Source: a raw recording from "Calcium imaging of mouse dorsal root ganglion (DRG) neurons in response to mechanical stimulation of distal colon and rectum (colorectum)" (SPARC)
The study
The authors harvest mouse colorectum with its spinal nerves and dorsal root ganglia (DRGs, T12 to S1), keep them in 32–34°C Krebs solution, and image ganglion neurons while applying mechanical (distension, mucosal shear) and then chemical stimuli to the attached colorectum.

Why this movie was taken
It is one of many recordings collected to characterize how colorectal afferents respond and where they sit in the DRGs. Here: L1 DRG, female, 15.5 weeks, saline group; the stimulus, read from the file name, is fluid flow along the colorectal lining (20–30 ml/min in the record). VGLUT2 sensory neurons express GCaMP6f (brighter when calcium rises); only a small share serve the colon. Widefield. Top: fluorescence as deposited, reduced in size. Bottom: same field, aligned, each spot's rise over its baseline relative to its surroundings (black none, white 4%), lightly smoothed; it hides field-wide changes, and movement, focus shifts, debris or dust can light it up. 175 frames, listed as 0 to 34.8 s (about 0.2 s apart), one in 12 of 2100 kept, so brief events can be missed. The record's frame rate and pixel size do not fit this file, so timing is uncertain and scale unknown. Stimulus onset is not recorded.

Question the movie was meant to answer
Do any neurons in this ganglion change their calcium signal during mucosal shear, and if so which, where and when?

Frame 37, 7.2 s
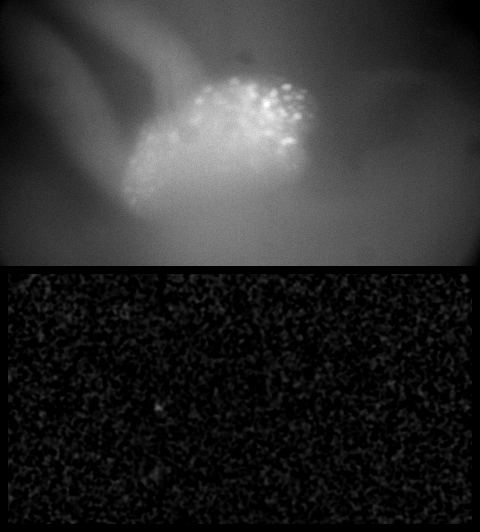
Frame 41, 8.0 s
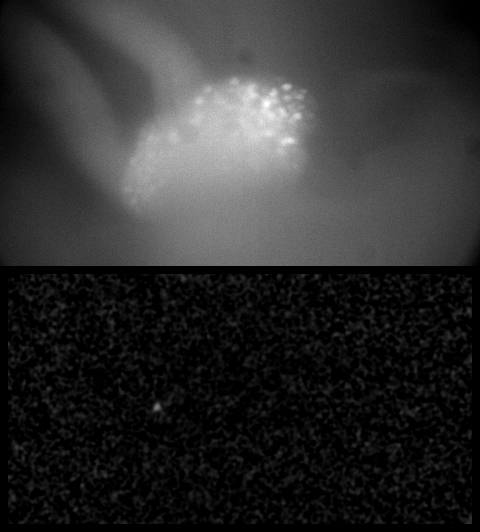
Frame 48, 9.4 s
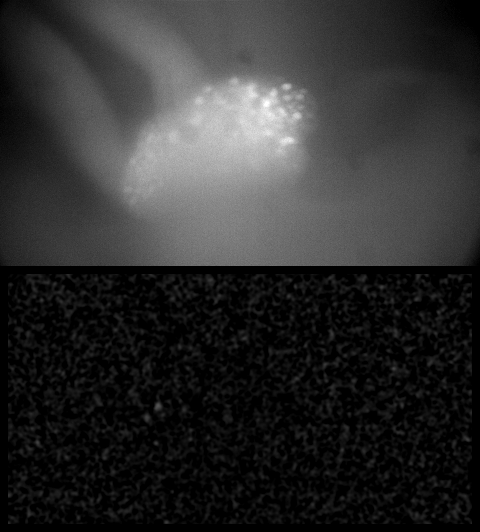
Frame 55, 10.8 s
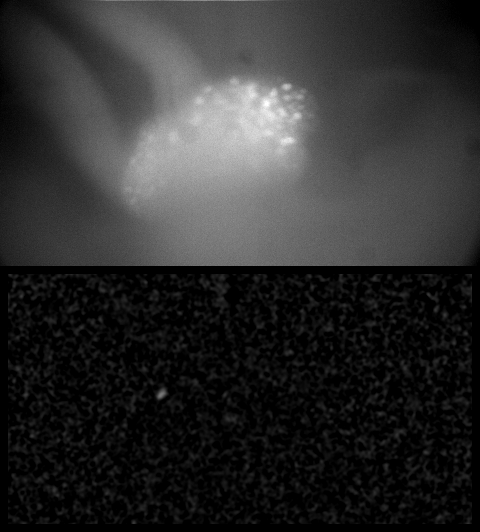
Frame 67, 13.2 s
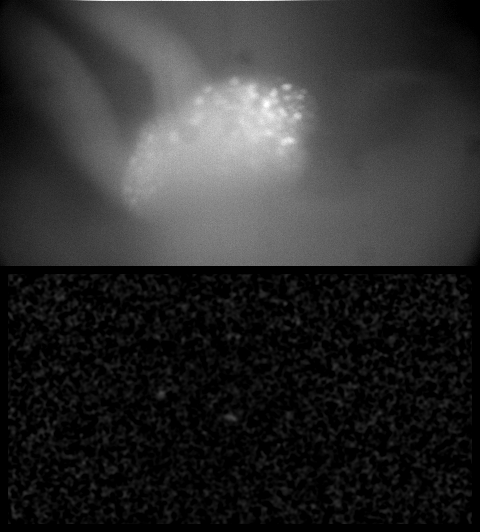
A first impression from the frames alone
One soma fires only while the ganglion is displaced, making it the likeliest shear responder. Seen: no convincing rise at this site before the ganglion shifts (about 5.2 s). A spot climbs from about 6.8 s and peaks near 7.8 s. Activity returns at 18.6-22 s and 25-27 s, then none is seen after the tissue returns (about 27.2 s). Known: mucosal afferents are usually silent at rest and answer light contact in bursts. Inference: displacement marks flow, so this cell is the best match to shear. Against it: the baseline is only about 5 s, the cell was silent for about 8 s of probable flow, and onset was not recorded.

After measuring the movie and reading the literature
Gut-stimulus neuron confirmed, but not shear-specific
One nerve cell in one mouse ganglion was active only while the attached gut was apparently being stimulated, in all four recordings of that ganglion, but it answered gut stretching at least as well as fluid flow, so it is not a pure flow or "light touch" sensor.

Three tests could not be run: alignment to a logged valve or pressure trace, a no-stimulus recording, and a repeat in another animal. What follows concerns 1 cell in 1 mouse, in 4 recordings.

A small spot on the trunk-side margin of this L1 ganglion behaves like a sensory neuron serving the colorectum. In the assigned movie it is quiet for five seconds, active at about 6.4-10, 18.6-22 and 25-27 s, and quiet once the ganglion settles. The signal is in the raw fluorescence as a compact soma (2.1 % against background SD 0.25 %), and survives a fit with its two active neighbours, motion and defocus. The derived panel therefore did not create it. Keeping one frame in twelve could hide brief events, so "silent" means no transient seen at 0.2 s spacing. The brightest spot at 18.8-19.8 s is neighbour C.

On this movie alone the link to stimulation is weak (p = 0.08). The sister movies decide. In 4 of 4 recordings, two of flow and two of distension, the cell has no active frames before onset or after the end at thresholds of 3-5 SD (joint p 0.0002-0.003; excluding the movie that suggested the idea, 0.005-0.022). None of six other active sites passes. Scanning the whole field for a rise after onset in all four movies returns this site alone.

Onset can be estimated. In the distension runs the ganglion moves in four steps of about 5 s, the published protocol. Displacement thus marks stimulation, which places flow at about 5-27 s; carrying the marker over to flow is inference.

The reader's interpretation needs correcting. Mucosal afferents by definition do not answer distension; this cell does, in 2 of 2 runs, in one more strongly than to flow. It is a stretch-sensitive afferent: muscular-mucosal, or muscular and excited by pressure accompanying flow. The ganglion moves under flow about as far as in the first two steps. Mechanism is untested.

Against a simple story: it is active in only 39 % and 21 % of the two flow windows, follows displacement poorly (r 0.29 and -0.16), and in one distension run stays partly active between steps.

Its near-silence at the fourth step is unusual, since published muscular-mucosal cells answer all four pressures. Motion is not the cause of its signal, for this is the largest displacement. But one run declines progressively and the other keeps a small blip, so adaptation explains it adequately; splanchnic muscular afferents are described as faster adapting than pelvic ones.

The nearest paper, PMC7991386, already describes these classes in thoracolumbar ganglia. What is left is one example: a real stimulus-locked afferent of a known kind, misread as shear-specific.

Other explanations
(1) Motion or focus artefact, <3 %: B near zero at the largest displacement (1.17-1.24 px); r with displacement 0.08-0.41, with focus -0.15 to 0.05; compact soma-shaped spot at matched displacement.
(2) Spontaneous firing falling in the windows by chance, about 7 %: plausible for each movie alone (p 0.08-0.34) and the evident pattern of C, D, E; argued against by the joint test and field scan. No no-stimulus recording exists to exclude it.
(3) Pure mucosal afferent, <5 %: by the published definition it should not respond to distension; B does in 2 of 2 distension runs.
(4) Bleed from A or C, <3 %: separate peaks; B is active in lyr1 movies where A is silent and C nearly so.
(5) Within the best explanation: pure stretch afferent excited by pressure accompanying flow (about 45 %) versus true muscular-mucosal afferent (about 35 %); inseparable without intraluminal pressure.

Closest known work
Nearest: PMC7991386 (opened). Same preparation and stimuli; muscular-mucosal afferents answer flow and all four pressures, and classes are plotted for T12-L2. Left as new: only one L1 example that is nearly silent at the fourth step.
PMC6513768 (opened, passages): same method in L5-S1; 18.4 % of L6 colorectal afferents muscular-mucosal. Differs: lumbosacral only.
PMC6288476 (opened, passages): review; muscular/mucosal afferents in mouse pelvic only, splanchnic muscular afferents adapt faster than pelvic. Differs: B is in L1, so it conflicts if muscular-mucosal and fits if it is an adapting muscular afferent.
PMC13254814 (opened, passages): bladder; a low-threshold type that plateaus, and rare constitutively firing units inhibited by noxious stimuli. Differs: bladder; B is quiet at rest and active at lower steps.

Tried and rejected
Phase correlation locked to a fixed pattern and underestimated motion (0.14 vs about 0.69 px); replaced by gradient-based registration.
A first raw ratio with the wrong panel row offset gave r = 0.14 for B; with the blob located in raw rows, r = 0.89.
The brightening white top row is also in the sister movies; not used as evidence.
My earlier post-hoc latency p values are withdrawn as headline evidence: lag depends on threshold.
Per-movie circular shifts are not significant (p 0.08-0.34).
Tight step-locking failed: in lyr2 B stays at 1.29 and 2.30 % in the gaps between steps 1-2 and 2-3 (0.18 and 0.58 % in lyr1); r of B with displacement over steps 1-3 is 0.08 and 0.33; inside the flow windows 0.29 and -0.16. GCaMP decay may explain part of this, not tested.
In main, B correlates best with displacement about 1.2 s later (r 0.53), i.e. it tends to lead each swing; exploratory, not tested for significance.
Other-animal movies: active cells but no clear match. Searches for afferents that stop at high pressure gave no colorectal match among papers opened.

